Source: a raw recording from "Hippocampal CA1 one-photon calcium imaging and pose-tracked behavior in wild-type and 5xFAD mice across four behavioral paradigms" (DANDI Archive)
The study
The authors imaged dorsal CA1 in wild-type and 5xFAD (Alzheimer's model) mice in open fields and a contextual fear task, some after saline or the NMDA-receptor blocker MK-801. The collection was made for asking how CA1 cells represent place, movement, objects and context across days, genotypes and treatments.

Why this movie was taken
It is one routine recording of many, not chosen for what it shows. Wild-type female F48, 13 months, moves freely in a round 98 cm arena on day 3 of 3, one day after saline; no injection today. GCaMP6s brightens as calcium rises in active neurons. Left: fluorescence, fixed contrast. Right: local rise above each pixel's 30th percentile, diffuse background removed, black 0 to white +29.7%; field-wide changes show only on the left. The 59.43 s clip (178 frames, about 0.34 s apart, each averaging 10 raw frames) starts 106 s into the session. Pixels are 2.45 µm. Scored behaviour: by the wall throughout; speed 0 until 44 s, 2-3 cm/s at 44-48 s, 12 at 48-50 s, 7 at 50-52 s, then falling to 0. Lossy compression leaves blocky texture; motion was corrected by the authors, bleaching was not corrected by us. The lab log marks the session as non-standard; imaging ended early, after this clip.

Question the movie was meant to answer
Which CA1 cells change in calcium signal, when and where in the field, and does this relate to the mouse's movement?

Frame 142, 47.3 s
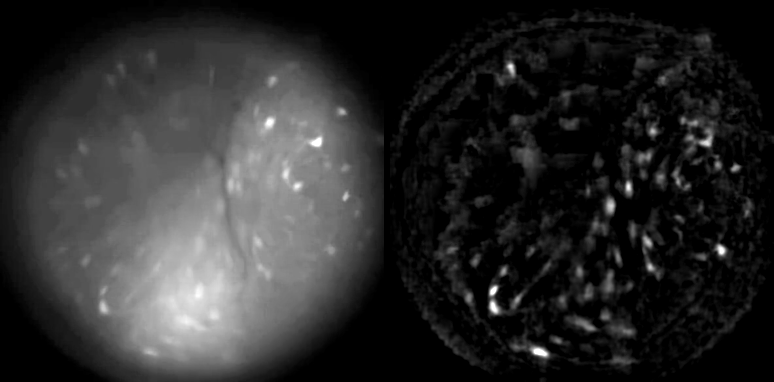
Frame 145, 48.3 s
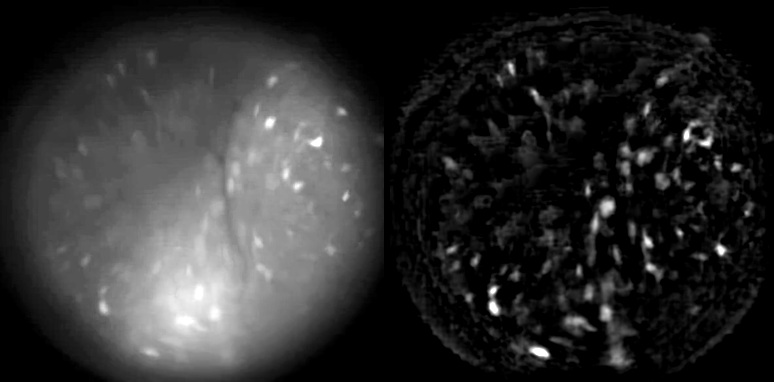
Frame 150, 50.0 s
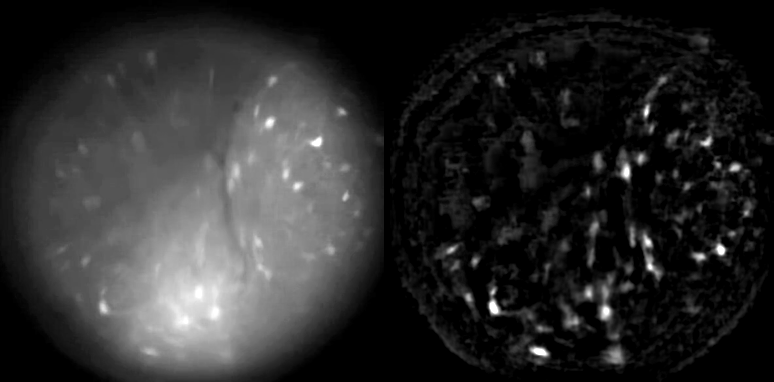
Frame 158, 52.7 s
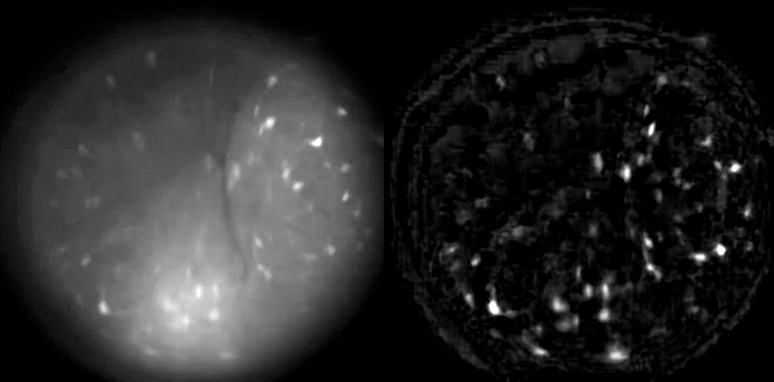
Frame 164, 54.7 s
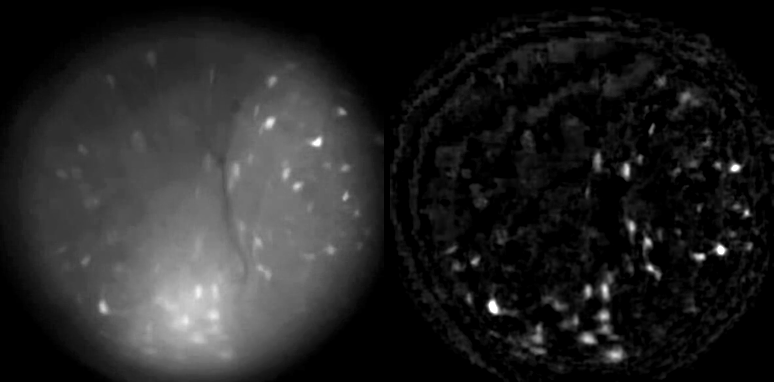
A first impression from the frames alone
One of two neighbouring cells stays raised for about 15 s, through the run and into the stop. Seen: one member of the pair peaks near 44.7 s and has largely decayed by 51 s. The other builds from about 44 s and is still among the strongest cells at 59.4 s, when the glow is back to its resting level. Known: a GCaMP6s response to one burst fades over about a second or more, and the partner's decay shows that clearance here can be faster than 15 s. Inference: the cell probably keeps bursting. It could carry a place signal for the stretch of wall where the mouse slows and stops, a persistent post-run state, or slow clearance in one heavily expressing or unhealthy cell. It matters because run-related CA1 firing usually drops when the mouse stops.

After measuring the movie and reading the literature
A bright hippocampal cell stays raised after running
When a still mouse stirred and briefly ran, one hippocampal cell slowly brightened and stayed bright for about ten seconds, to the end of the clip, while its neighbour faded; the same cell held a similar long raised state two days earlier without a real run, so a run is not needed, but whether place, arousal or slow calcium clearance causes it is untested.

The place test comes first because it cannot be done: no positions, repeat visits, spikes or full-rate traces were available. What follows is about one cell in two clips.

The mouse sat still by the wall for 44 s, then stirred, ran and stopped. Two neighbouring CA1 cells joined the general brightening, as the first reader said. The upper one shot up within a second and faded with a time constant of 3.7 s. The lower one climbed for about five seconds, levelled off, and kept 92% of its rise when the clip ended ten seconds later. The field glow was itself raised until about 57 s, so the cell stands alone over a resting field for only the last two or three seconds.

The signal is cellular: fitting both footprints keeps it, and 11 displaced patches do not show it. It is the longest of 115 regions, but not unique: five of nine other bright resting cells also stayed raised, less strongly. Its measured length depends on how much surround is subtracted.

The cell is bright even at rest and can be found at the same pixels two days earlier. The mouse then moved at no more than 2 cm/s, yet the cell again rose and held, for 15-20 s after surround subtraction (2.7 s without). So in 1 of 1 other clip a run was not needed. Persistence matches between days in the 44 other cells (rho 0.54), falling to 0.31 (p 0.04) once brightness and amplitude are controlled. Runs of ten seconds or more occur in 4 of 4 other mice.

I read this mainly as a trait of a slow, bright cell. The mechanism is open. On day 3 a leaky integral of whole-field brightness with an eight-second memory fits the trace almost completely (R2 0.977), so ordinary network drive with slow clearance is enough and continued bursting need not be assumed. The same filter fails on day 1 (R2 0.18), so it is not the whole account. The cell's own clearance time could not be fixed: estimates run from 3 to 12 s with gain and to 28 ± 21 s when demixed. No separate bursts are resolved, though averaging ten raw frames could hide them.

A place signal is weakened, not excluded: the rise follows the field by one frame, before the fast run.

The record does not mention this and no dataset paper was found. The nearest paper opened shows CA1 cells active in still mice at state transitions (PMC13400744); persistent firing for tens of seconds is known in slices and under anaesthesia (PMC3952511; PMC12714023). What is left as new is one untyped example.

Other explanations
1. Slow clearance or near-ceiling indicator in a heavily expressing or unhealthy cell following network drive, about 0.45 as mechanism within the cell-trait reading. For: high resting brightness, smooth top, day-3 integrator fit. Against: the same filter fails on day 1; a visible neurite argues weakly against gross ill health.
2. Place signal for the wall stretch, about 0.15. For: both F48 clips are by the wall throughout. Against: rise starts one frame after the field's, before the 12 cm/s bout, and persists through it. Not testable without positions.
3. Run-specific post-run state, about 0.1. Against: the day-1 hold without a run (1 of 1). A state following any activity or arousal change overlaps with the best reading.
4. Neuropil, spill-over, focus or clipping as the whole cause, about 0.05: displaced ROIs null, A separable, left panel unsaturated on day 3. But length depends on surround gain, and on day 1 up to 7 pixels near B reach 250 or more in sampled frames.

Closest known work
Nearest: PMC13400744 (passages opened): CA1 place cells in head-fixed mice keep coding location in immobility, driven by cells that raise firing at behavioural-state transitions. Same: activity in a still animal tied to state. Differs: electrophysiology, place fields known. Left as new here: only one untyped cell with a long raised calcium signal in two clips.
PMC3952511 (passages opened): persistent barrage firing in neurogliaform cells for tens of seconds after intense drive; CA1 in slices, in vivo in anaesthetised neocortex. Differs: induced; cell type known.
PMC12714023 (passages opened): CA1 cells in slices with carbachol, firing decaying with tau 1.1-49.3 s. Differs: in vitro.
PMC6428725 (passages opened): CA1 oriens interneurons in locomotion and immobility; no long plateau after stopping in the passages read.
PMC5904127 (passages opened): GCaMP nuclear accumulation and calcium dysregulation; supports the expression rival in general only.
PMC8775446 (passages opened): CA1 miniscope free exploration; no plateau passage found.

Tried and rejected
Rejected as whole causes of B's day-3 plateau: display clipping, focus shift, neighbour spill-over, neuropil.
My earlier argument that the falls at the clip starts rule out passive clearance is withdrawn: those time constants depend on gain, other bright cells fall too, and the day-3 trace is fitted by an 8 s integrator.
Deconvolution into discrete bursts: no onsets above noise; implied input stays positive on the plateau for assumed tau 1.5-6 s and nears zero for 12 s, so the answer depends on tau.
The end of day 1 was not used as a decay, because the fall there grows with surround gain (end/max 0.86 to 0.65). Searches for long single-cell plateaus in freely moving CA1 imaging and post-run interneuron activity gave no match.
Data handling: averaging 10 raw frames hides onsets closer than 0.34 s and could smooth a burst train into a flat top; the clip cuts off the plateau, so its length is a lower bound; the 30th-percentile baseline and 8-bit contrast affect the right panel, not the left-panel step. Motion correction and lossy compression are unlikely to make a step in one cell, but the full-rate video was not available to check.

